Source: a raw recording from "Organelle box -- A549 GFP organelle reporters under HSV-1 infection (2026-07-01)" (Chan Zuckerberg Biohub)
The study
Live A549 human lung adenocarcinoma cells, each well carrying one GFP-tagged organelle marker, are left uninfected or given mCherry-tagged herpes simplex virus 1 (HSV-1) at MOI 3 and imaged on a spinning-disk confocal.

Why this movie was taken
It is one of 16 infected fields (well B4) with GFP-tagged ACTB; 9 uninfected fields (well A4) are the control. Nobody chose it for what it shows. Four panels show one field. Top left: GFP-ACTB, a marker for the actin cytoskeleton, as a maximum projection that may not span the cells' whole depth. Top right: label-free phase, one plane. Bottom left: the virus's mCherry, which fills infected cells, one plane. Bottom right: Hoechst (DNA), one plane. There are 7 frames, at 0, 3, 6, 9, 12, 15 and 18 h after virus was added; 0.351 µm per pixel. Cells can move, divide or detach unseen between frames. Fluorescence is shown with gamma 0.7 and fixed contrast, and the brightest parts can saturate. Bleaching, drift and focus are not corrected. Fields of one well may overlap and are not independent replicates.

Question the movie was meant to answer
Do the actin reporter, cell shape, viral mCherry signal and nuclei change over 18 h after HSV-1 is added, and if so when and in which cells?

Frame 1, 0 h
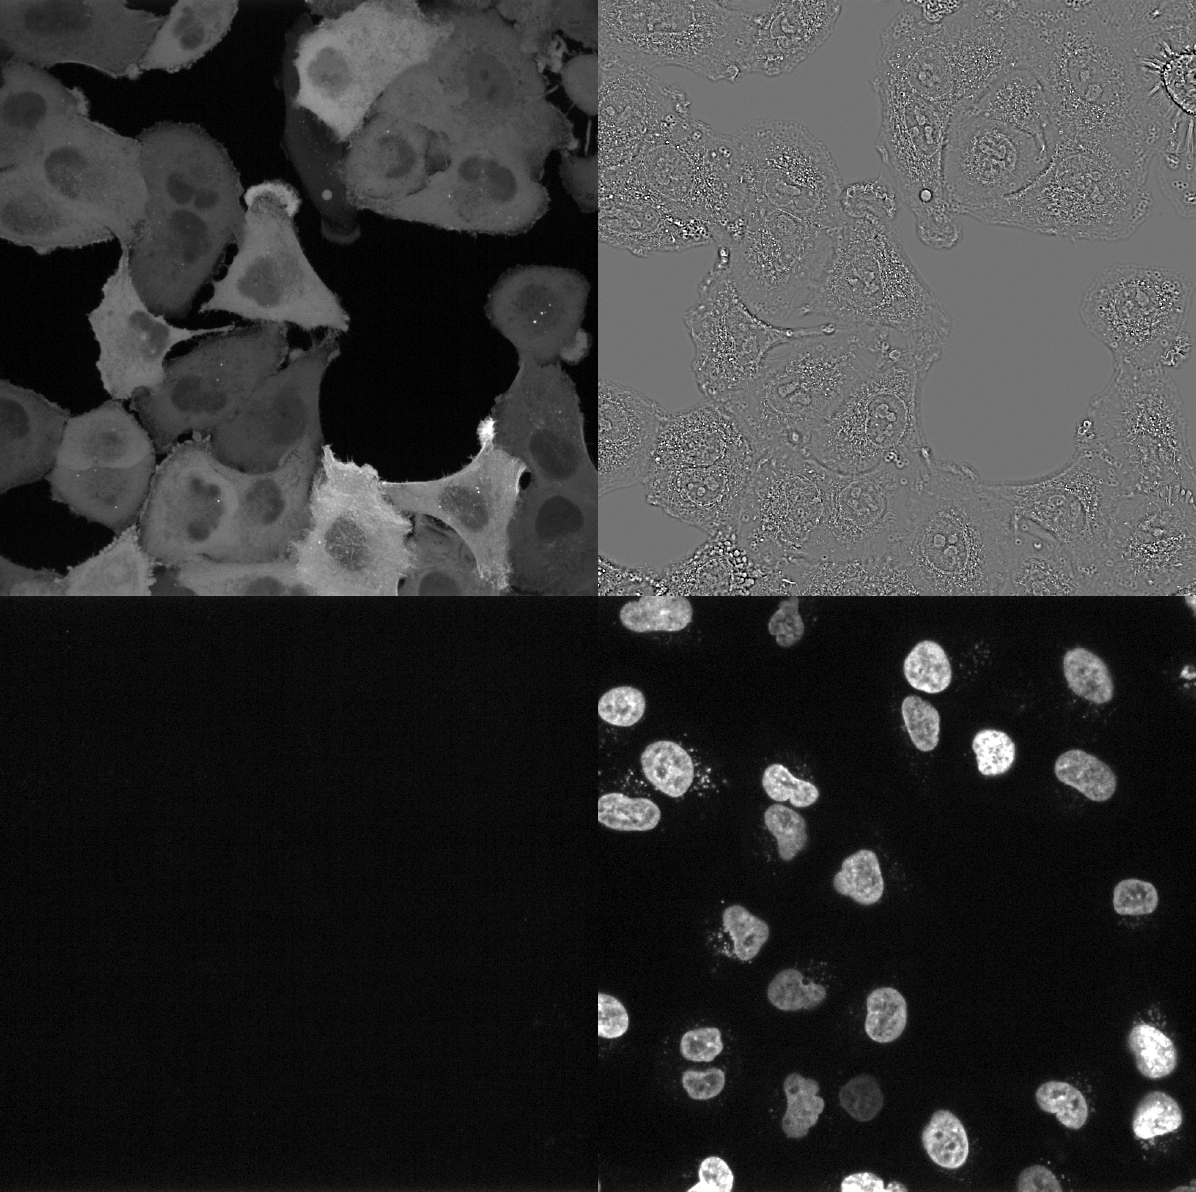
These A549 cells are flat lung epithelial cells that grip the dish, and each other, through a cortex and protrusions built of actin that constantly assembles and disassembles. GFP-ACTB reports both free subunits and filaments, so the cytoplasmic haze is probably largely unpolymerised or unresolved actin. Filament-rich structures stand out: a ruffle capping the triangular cell, spiky and ruffled borders on the brightest cells beside the gap, and fine fibres across one of them. Brightness differs several-fold between neighbours, most likely through unequal reporter expression, so each cell is best compared with itself.

From other work, HSV-1 fuses with the cell, its capsid rides microtubules to the nucleus, and viral genes are then expressed in sequence. Viral DNA replication compartments displace host chromatin, and infected cells often round up. At MOI 3, about 95% of cells should receive infectious virus if the titre holds here.

At 0 h no cell shows mCherry above background, as expected before viral gene expression; this cannot tell us which cells have bound virus. Most cells are well spread, with textured nuclei and dark nucleoli, and some appear binucleate. One rounded cell at the field's edge, held by retraction-fibre-like spikes, is already rounded, possibly in mitosis or detaching, so rounding alone will not prove infection.

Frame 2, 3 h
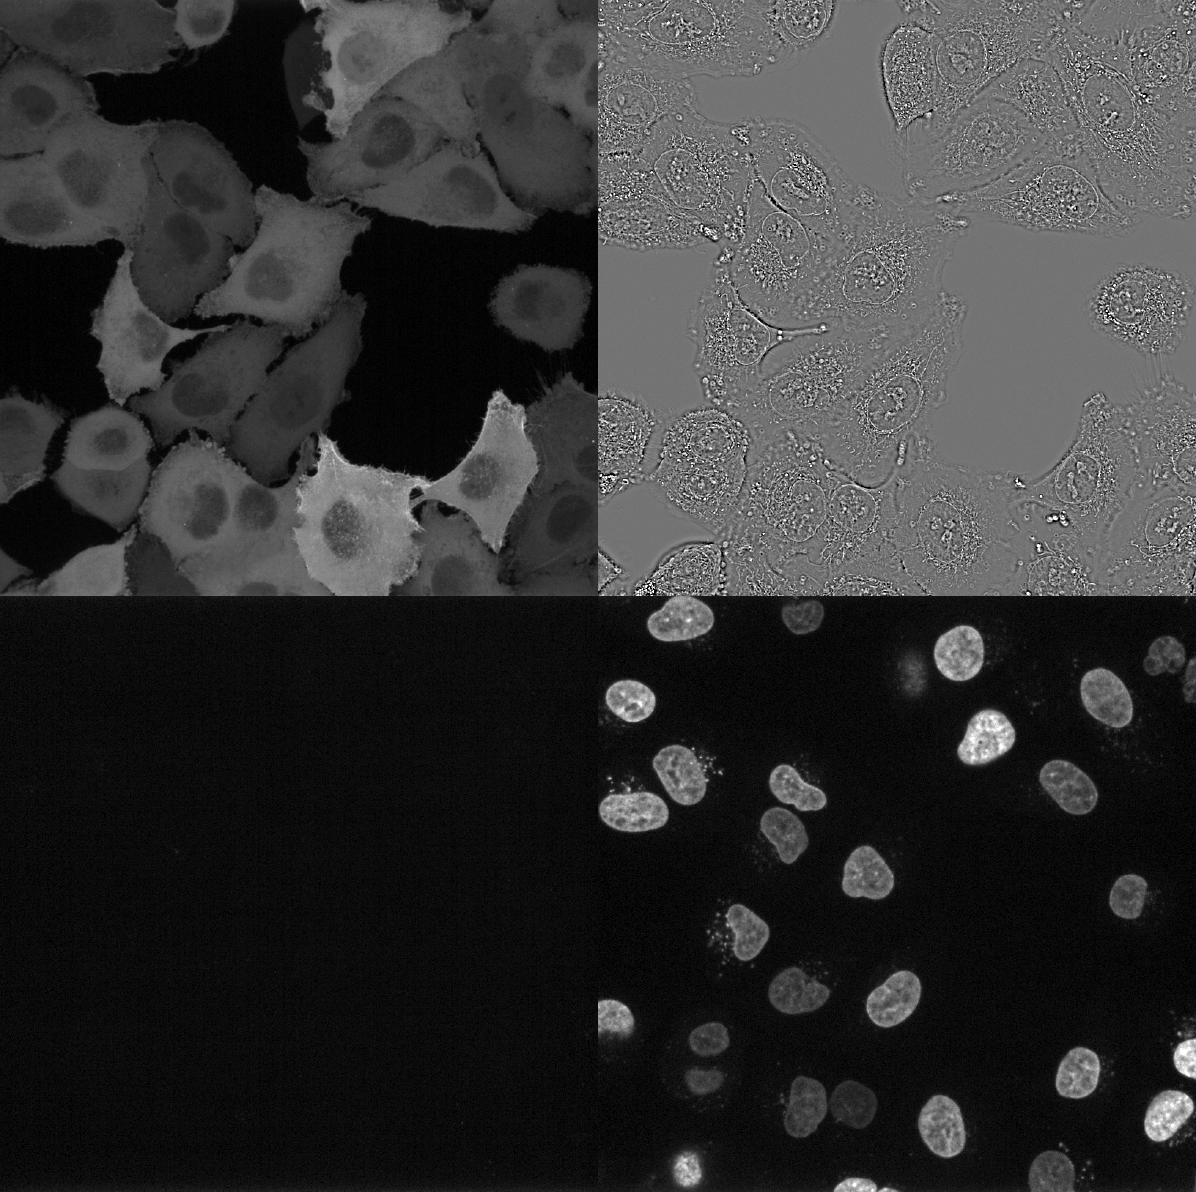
The cells are still remodelling their actin as motile, adherent epithelial cells do, and no cell yet shows viral mCherry above background. From other work, immediate-early and early HSV-1 genes can already be active by 3 h, but a reporter must also accumulate and mature, so the dark channel does not mean the cells are uninfected.

The triangular cell has lost its capping ruffle and spread a broad, spiky edge into the gap. The bright cell beside the gap has withdrawn its long bridge and become more compact, while the isolated cell has pulled back from its neighbour, leaving thin retraction fibres. One dim cell has narrowed and its nucleus has blurred, probably because it has thickened or lifted.

Many nuclei look dimmer, with less distinct nucleoli, but none shows clear chromatin displacement. Hoechst signal per nucleus falls about 35% here, against 9–18% in three uninfected fields, so bleaching alone may not explain it, although focus and staining could differ between wells. Uninfected cells also reshape their edges in this interval and total cell cover here is unchanged (72 to 73%), so these shape changes cannot be assigned to virus.

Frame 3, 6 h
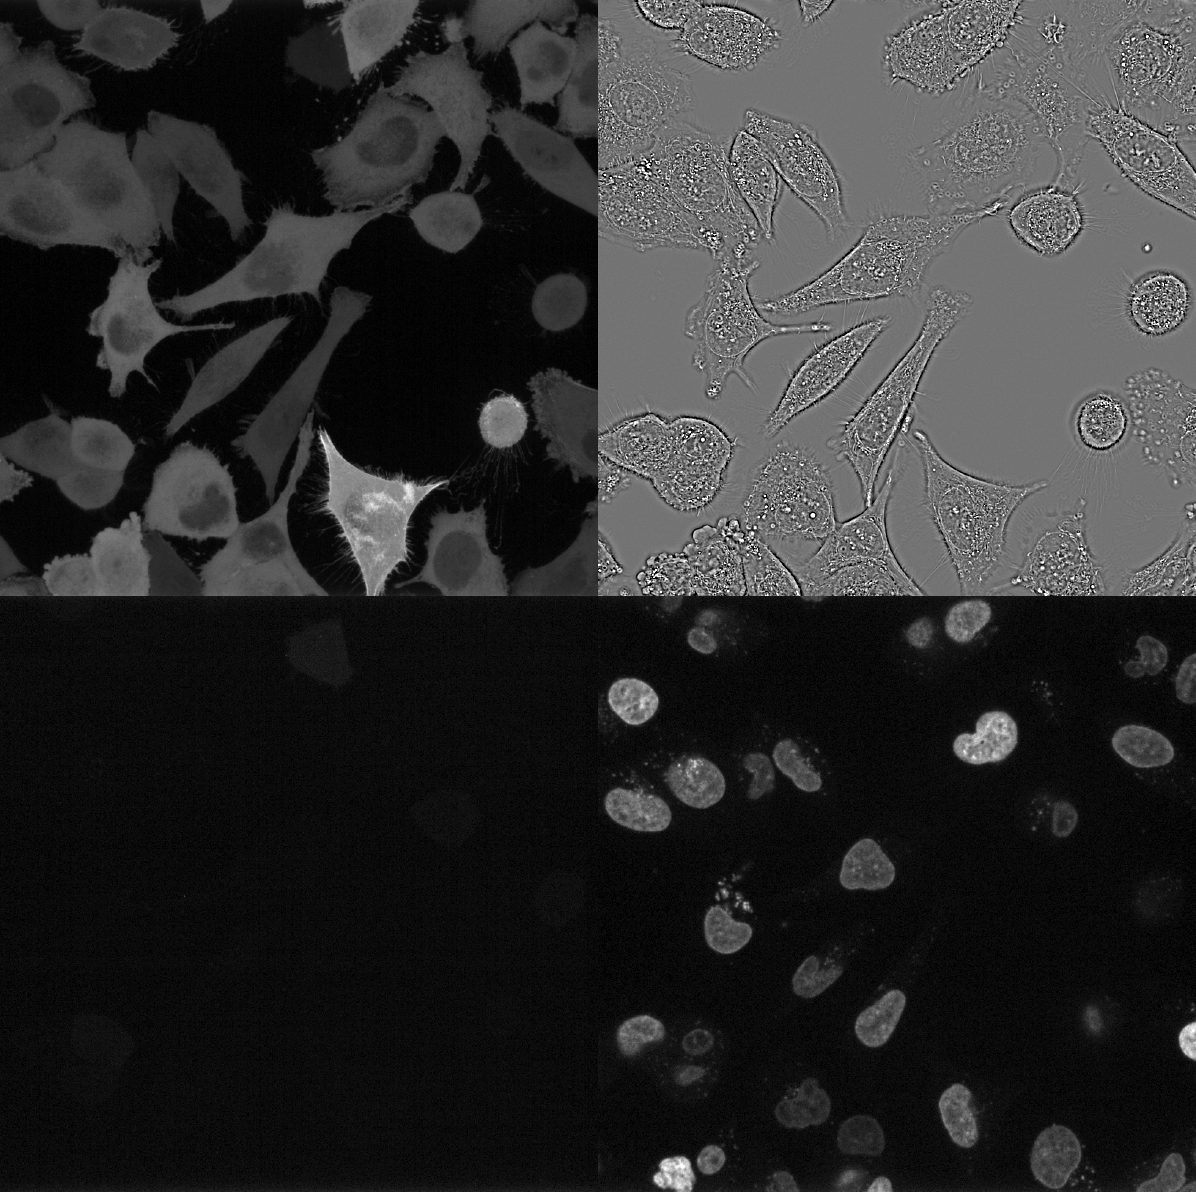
Many cells have pulled in their edges and lost contact with neighbours, and viral mCherry is now barely above background in a few. The two rounded cells at the gap's edge (one of them the isolated cell), the tightly joined pair and a dim polygonal cell show this first expression. That last cell is not rounded, and the brightest rounded cell shows no clear mCherry, so rounding and detectable reporter do not yet match one-to-one.

The retraction probably combines actomyosin contraction with weakening adhesion: central cells narrow into spindles, while the rounded bright cell leaves long retraction fibres. Its former neighbour becomes spiky, with bright actin patches over its body, probably dorsal ruffles or gathered cortex. Several spread cells persist.

One cell at the field's edge blebs beside a bright, lumpy nucleus, possibly dying. Fading nuclei in rounded cells may have left focus. Cell cover falls from 73 to 51% of the field, whereas uninfected cells keep spreading, to 86–90%. The collective retraction therefore belongs to the infected well, and HSV-1 is its likely cause even in cells whose reporter is still dark.

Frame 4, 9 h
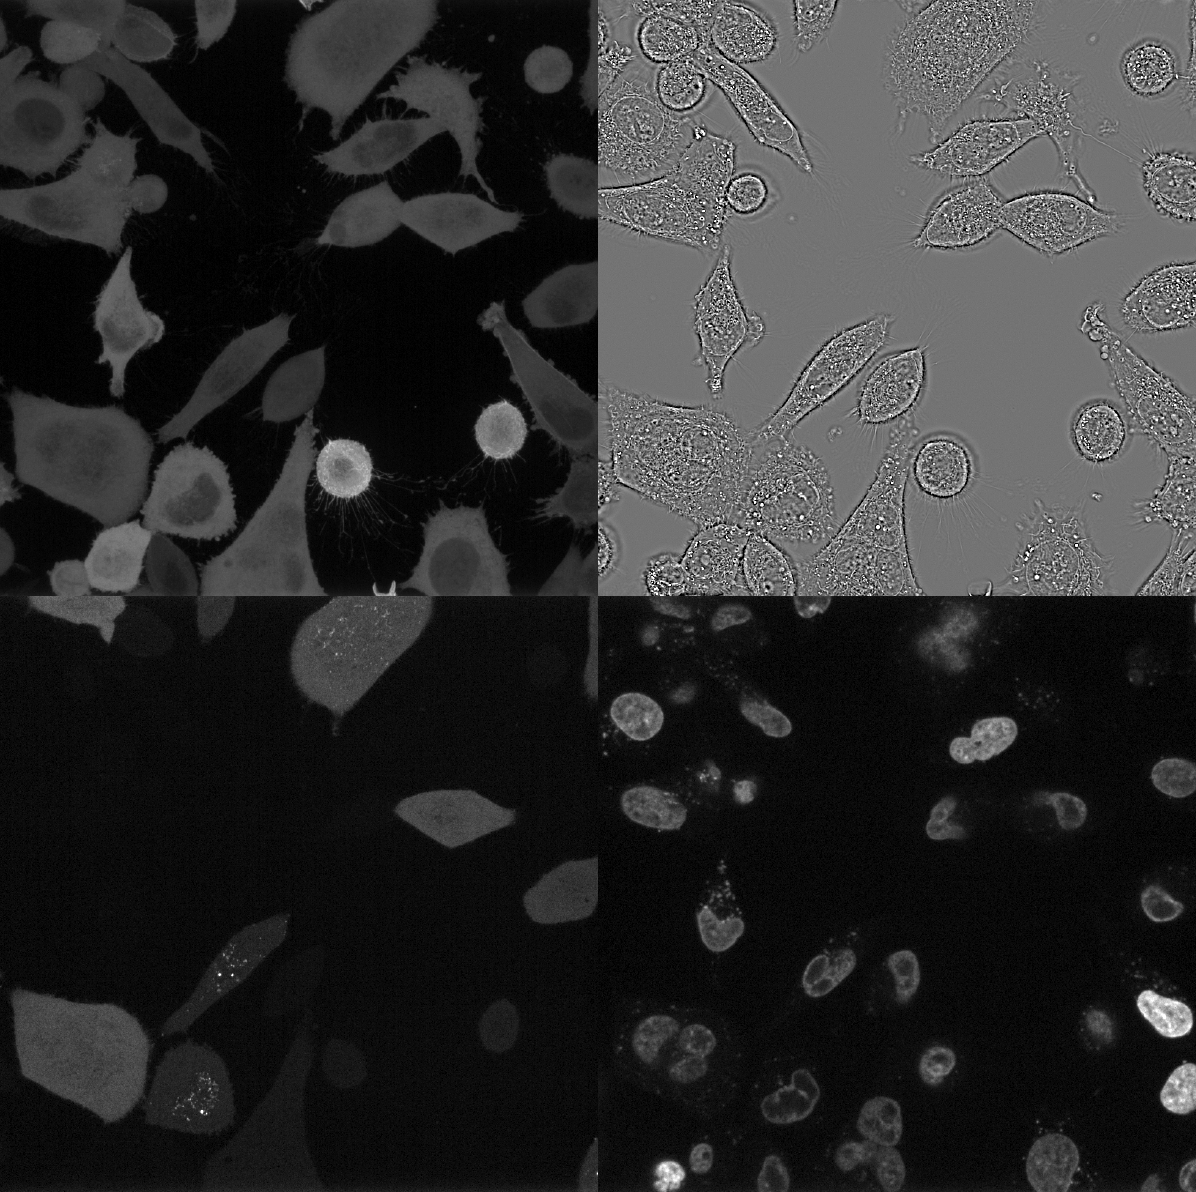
Viral gene expression has strengthened unevenly: mCherry now fills several cells, while others remain near background. Infected cells are not simply rounding: both gap-edge cells that rounded by 6 h, with faint mCherry, are now spread lenses with clear signal. The brightest actin cell has instead collapsed into a ball on radiating retraction fibres, with barely detectable mCherry, so rounding still does not track reporter level.

The tightly joined group, three outlines at 6 h, is now one flat body with uniform GFP-ACTB and mCherry around clustered nuclei. The dim polygonal cell and its brighter neighbour likewise became one cell of intermediate GFP brightness. Both suggest cell–cell fusion, which HSV-1 glycoproteins can drive, though the 3 h gap hides the merging.

Several nuclei, including those of the spindle and spiky cells, now show chromatin rims around dark interiors, consistent with replication compartments displacing DNA. Their cytoplasmic mCherry puncta are possibly lysosomal or aggregated reporter.

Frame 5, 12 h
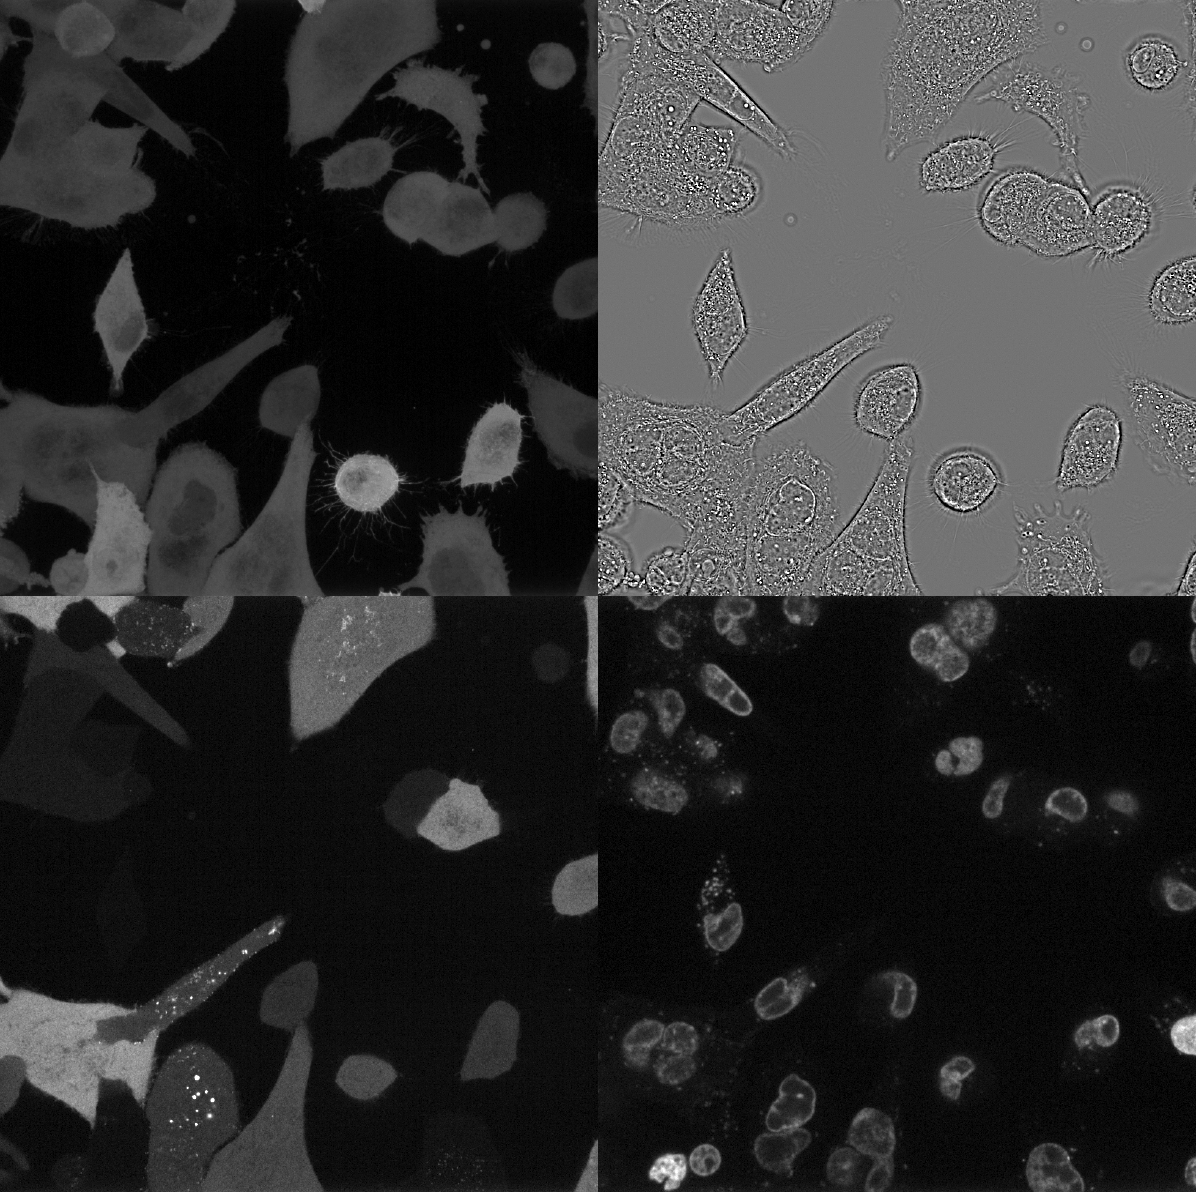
Viral gene expression has risen in cells already positive and reached others that were near background. The tightly joined multinucleate body and the gap-edge lens cell now have much stronger mCherry, and the collapsed bright-actin ball is clearly positive. Its fellow ball has respread while its mCherry rose, so rounding is reversible and not a simple consequence of expression.

Another fusion is likely: the spiky cell has lost its spikes and flattened, and its dim neighbour's outline is gone. The body now holds two nuclei in GFP-ACTB of intermediate brightness, as mixed cytoplasm would produce. Beside the upper spindle, at least two spread cells that were separate at 9 h have also become one broad body with level, faint mCherry around several nuclei, so they too have probably fused. Contact alone does not mix cytoplasm, however: the lower spindle touches the joined body yet keeps its own, dimmer mCherry.

Chromatin rims now appear in more nuclei, including the upper spindle cell, where mCherry is only faint. The diamond-shaped cell has a hollowed nucleus with barely detectable mCherry, so nuclear remodelling and reporter level can be uncoupled.

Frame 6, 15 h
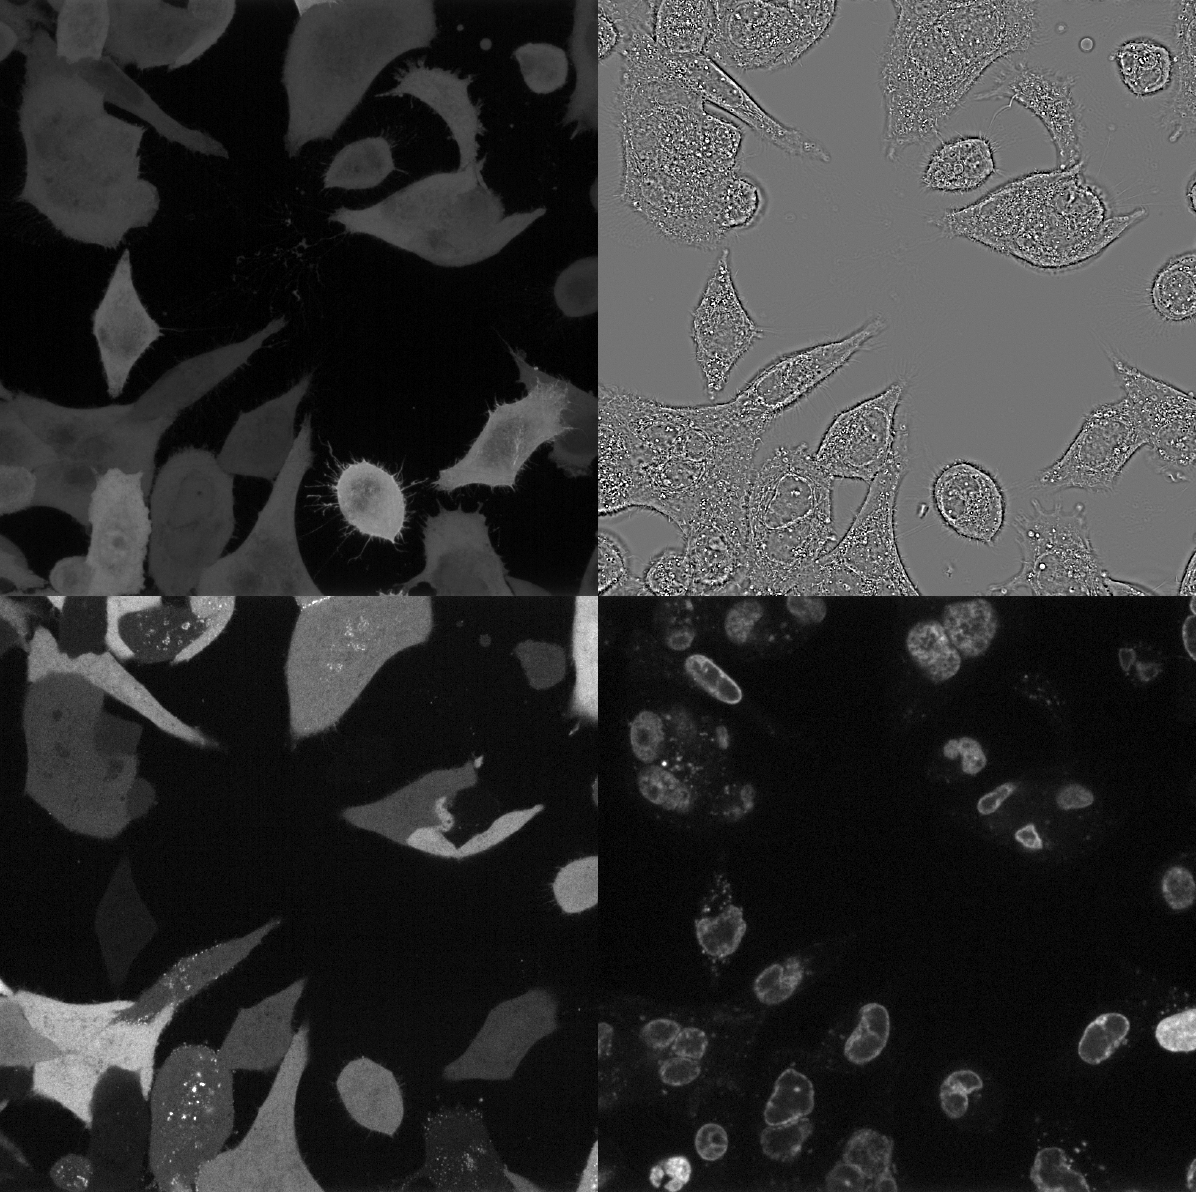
Viral gene expression is still rising while many cells remain adherent and several re-extend. The upper spindle cell, whose chromatin formed a rim while mCherry was faint, is now strongly positive, about sixfold above its 12 h level, so in this cell nuclear remodelling came before most reporter accumulation. The broad polygonal body beside it has also brightened. The diamond cell remains barely positive despite its remodelled nucleus.

The respread actin-bright cell flattens further and meets its neighbour, and the collapsed ball becomes teardrop-shaped while keeping its retraction fibres. Rounding is therefore often reversible, and the actin machinery still works in infected cells.

The three rounded cells near the curved cell have spread into what looks like one GFP-ACTB body, yet mCherry shows intermediate, bright and nearly negative territories with sharp borders. They are probably closely packed or overlapping, without cytoplasmic mixing, so a merged actin outline alone cannot prove fusion. In the binucleate body, mCherry remains level around both nuclei, as one shared cytoplasm would be.

